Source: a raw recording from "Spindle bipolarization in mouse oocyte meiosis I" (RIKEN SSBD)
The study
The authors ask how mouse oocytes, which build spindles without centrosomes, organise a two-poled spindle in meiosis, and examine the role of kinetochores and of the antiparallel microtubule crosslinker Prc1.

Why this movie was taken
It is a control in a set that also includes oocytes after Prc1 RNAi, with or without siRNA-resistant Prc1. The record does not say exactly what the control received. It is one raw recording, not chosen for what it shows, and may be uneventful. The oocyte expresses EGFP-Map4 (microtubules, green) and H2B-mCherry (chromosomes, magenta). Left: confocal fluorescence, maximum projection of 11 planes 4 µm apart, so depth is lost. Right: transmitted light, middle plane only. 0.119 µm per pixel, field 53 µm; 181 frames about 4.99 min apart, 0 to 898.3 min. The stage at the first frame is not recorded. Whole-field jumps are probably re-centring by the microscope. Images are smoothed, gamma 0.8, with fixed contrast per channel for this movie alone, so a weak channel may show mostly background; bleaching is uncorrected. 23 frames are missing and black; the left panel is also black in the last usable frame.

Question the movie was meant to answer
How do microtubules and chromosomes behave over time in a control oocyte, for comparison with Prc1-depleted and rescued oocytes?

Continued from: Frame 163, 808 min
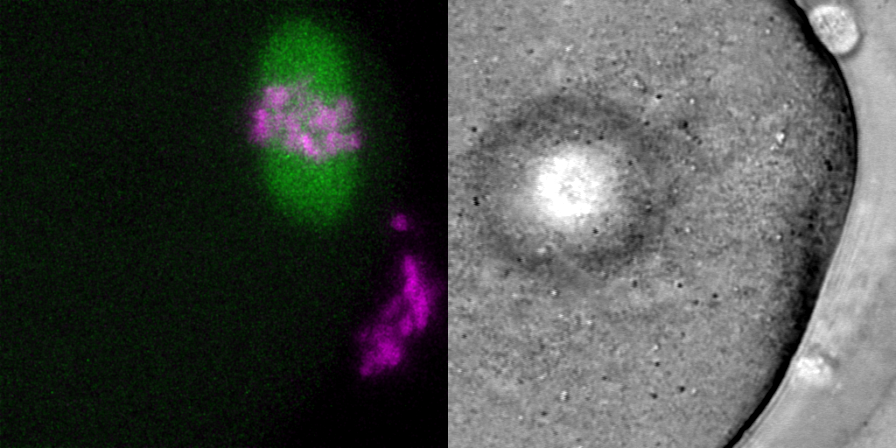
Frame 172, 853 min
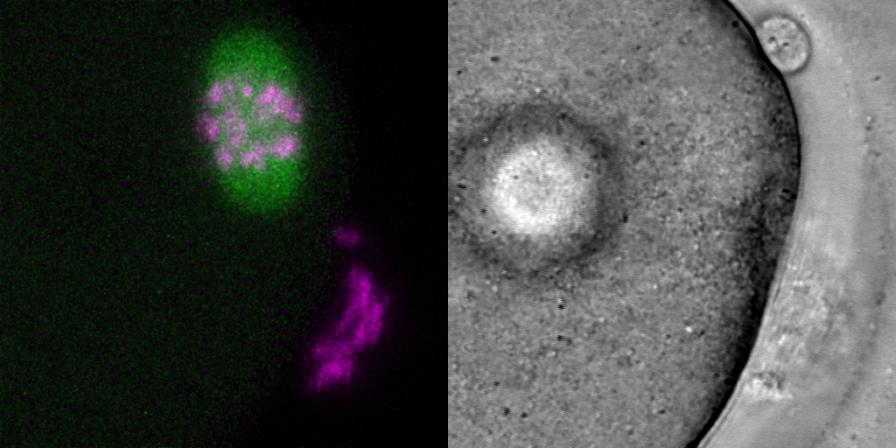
The oocyte is still holding metaphase II, and its spindle is probably tilting out of the image plane rather than starting anaphase. After 823 min its H2B-mCherry band deepens gradually, and by 853 min about 15 or more separate dyads form a ring 9–11 µm deep around a sparser centre. Over the same period the EGFP-Map4 spindle shortens in projection from about 25 to 22 µm, while staying about 12 µm wide. A tilt of roughly 30° would explain both changes: a plate 11–12 µm across and about 5 µm thick would then look about 10 µm deep. Anaphase would more likely part two sets and lengthen the spindle. Some true loosening of the plate remains possible. Map4 also becomes slightly brighter over the spindle as it shortens, as expected when more of its length lies along the line of sight, so there is no sign of microtubule loss.

The polar body's granular ghost reappears at 818–823 min, vanishes at 838 and returns by 848, as the droplet changes focus. I was therefore wrong to read its earlier fading as dispersal: much of the debris persists. Its chromosomes remain condensed and Map4-free.

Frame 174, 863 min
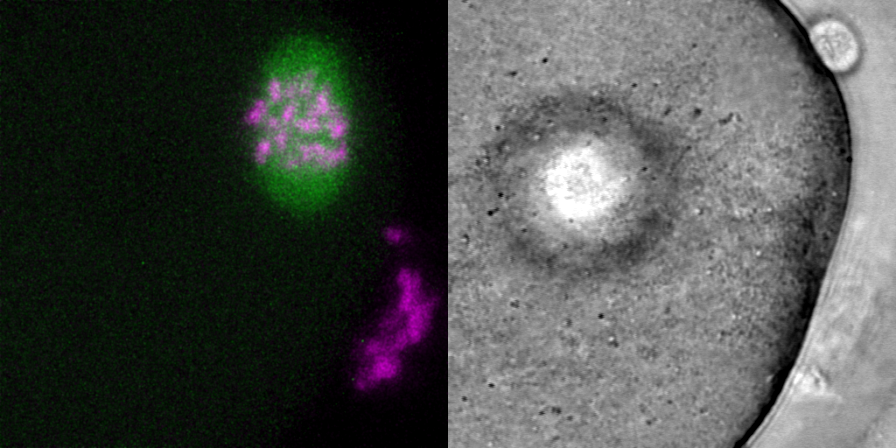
The oocyte is still holding metaphase II, with no sign of sister separation. Its H2B-mCherry bodies stay spread over about 11 µm along the spindle axis, but by 858 min several lie across the sparse centre of the earlier ring, and at 863 min they form a scattered, filled patch. The dyads therefore probably occupy a disc-like plate, seen obliquely, rather than a fixed hollow ring; small kinetochore-driven movements or a slight roll could bring some into the centre.

The EGFP-Map4 spindle remains about 21–22 by 12 µm, with both ends free of chromosomes. Its shortened outline still favours tilt over anaphase, although some real loosening of the plate cannot be excluded in projection.

The dead polar body's chromosomes stay condensed and Map4-free. Its debris looks fainter as the droplet also changes focus, so this is not evidence of dispersal. The oocyte's surface remains intact, and most displacement is shared by both cells.

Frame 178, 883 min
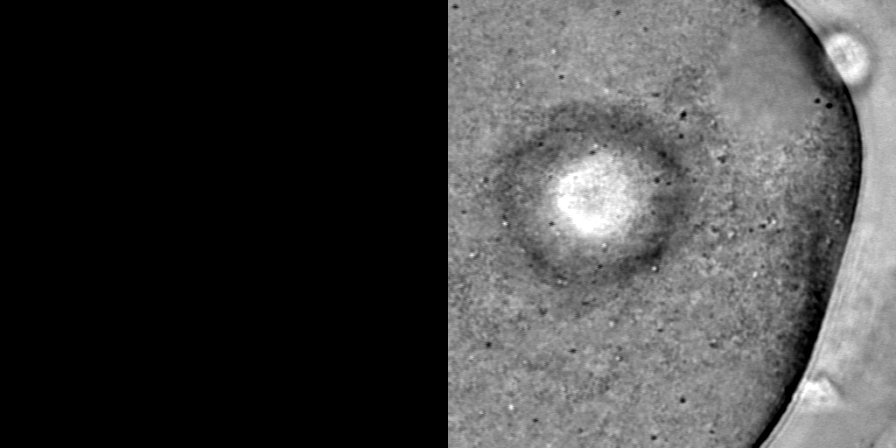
The oocyte is still holding metaphase II at 873 min, the last moment here with fluorescence. Its dyads stay condensed and individually visible, filling a patch about 11 µm deep that now slants across the spindle. No two sets part, and the EGFP-Map4 spindle stays about 22 by 12 µm with both ends chromosome-free. The slant is probably a small change in spindle tilt or dyad position rather than sister separation.

The missing fluorescence at 878 and 883 min is an acquisition gap, not loss of microtubules or chromosomes, so the plate cannot be assessed then. In transmitted light at 883 min, the oocyte has a smooth, granule-free patch about 12 µm wide near the cortex, overlapping one half of the spindle's last position. The spindle probably excludes organelles there; a tilted spindle could cross the middle plane only partly, though focus changes also alter the patch.

The oocyte's surface stays intact, with no second polar body bulging in this plane. The dead polar body's chromosomes were unchanged at 873 min.

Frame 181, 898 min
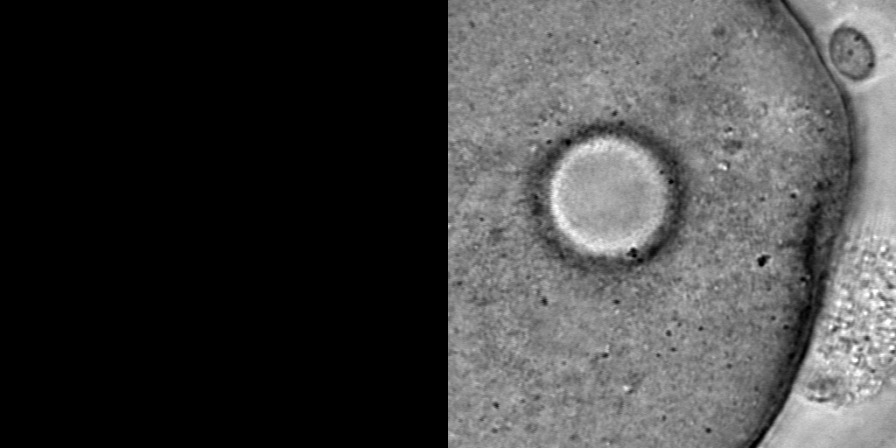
The oocyte remains intact to the end of the recording, but its meiotic state cannot be checked, because fluorescence is missing throughout. Metaphase II, last seen at 873 min, probably persists: no second polar body bulges from the smooth surface in this plane. That is weak evidence, since anaphase could begin unseen within 25 minutes.

The granule-free patch near the cortex disappears between 883 and 888 min and does not return. The droplet snaps into focus as a sharp 14 µm disc in the same step, so the middle plane has probably left the spindle's organelle-poor zone; spindle disassembly is not shown.

The dead polar body's coarse, granular remains reappear against the oocyte, about 20 µm long, supporting persistence rather than dispersal. The small oval body nearby, unidentified, may be a cell fragment.

As a control, this oocyte took roughly seven hours from envelope breakdown to anaphase I, keeping two poles despite unsteady early chromosome alignment.

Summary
A mouse oocyte without centrosomes must gather microtubules around its chromosomes, sort them into two poles, and divide unequally. Here the nuclear envelope and nucleolus disappeared between 45 and 55 min. EGFP-Map4 clusters merged into one elongated mass by 95 min, with chromosomes along its whole length; it rounded by 165–185 and became a two-ended spindle on a new axis by 210. Chromosomes then formed a band. A few strayed toward the ends at 264–274 min and rejoined it, and a lasting plate was present from about 359 min, while the spindle moved to the cortex. Homologues probably began to part between 464 and 469 min, about seven hours after envelope breakdown, and were two clear sets by 479 with no visible laggard. A furrow narrowed the central spindle by 489 min, forming the first polar body. Without an interphase nucleus, Map4 gathered around the oocyte's chromosomes by 559 min, looked two-ended by 584, shortened and turned, and held a metaphase II plate by 729–749. The polar body rounded at 749 min and lost its soluble Map4 by 764. No second anaphase was seen up to 873 min, when fluorescence ended, consistent with metaphase II arrest.

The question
The movie answers partly. For one oocyte it gives a clear control sequence: microtubule clusters and merged mass (15–95 min), two-ended spindle (210), loose then stable alignment (210–439), anaphase and central spindle (469–504), and a metaphase II spindle (659–873). Two-ended organisation preceded stable alignment by about two and a half hours, and segregation looked clean. It cannot show what Prc1 or kinetochores contribute: neither is labelled, no depleted or rescued oocyte is shown, and the exact control treatment is unrecorded. Projection, tilting, five-minute sampling and missing frames also limit claims about pole focus, attachments and individual chromosomes.

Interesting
1. The polar body's chromosomes separated into distinct bodies (569–579 min) as Map4 formed an elongated body, alongside the oocyte's second spindle. It may share rising Cdk1 activity; I am moderately sure of the parallel timing, but not of a true spindle. Cdk1 sensors and tubulin imaging in both cells would test this.

2. The polar body rounded within five minutes, lost about half its diffuse Map4 from 749 to 759 min and all of it by 764, while most condensed H2B remained and the oocyte kept its Map4. Leakage followed by membrane rupture, after the cytoplasms had sealed, is likely; its cause is unknown. In the rescued oocyte of the same set the polar body still held Map4 at about 870 min, so loss is not inevitable. Membrane-impermeant dye, caspase reporters and lower light doses would separate natural death from photodamage.

3. The meiosis II spindle gained a nearly chromosome-free end about 25 min after a faint microtubule ball, whereas meiosis I needed about two and a half hours from envelope breakdown to free its ends, although its mass had lengthened early. Leftover spindle factors or smaller size could speed sorting. The comparison is tentative: the second spindle then shortened and settled on its lasting axis only by about 650 min, and tilting blurs both timings. Three-dimensional imaging of many oocytes, with pole markers and kinesin-5 or Prc1 perturbation after anaphase I, would test it.

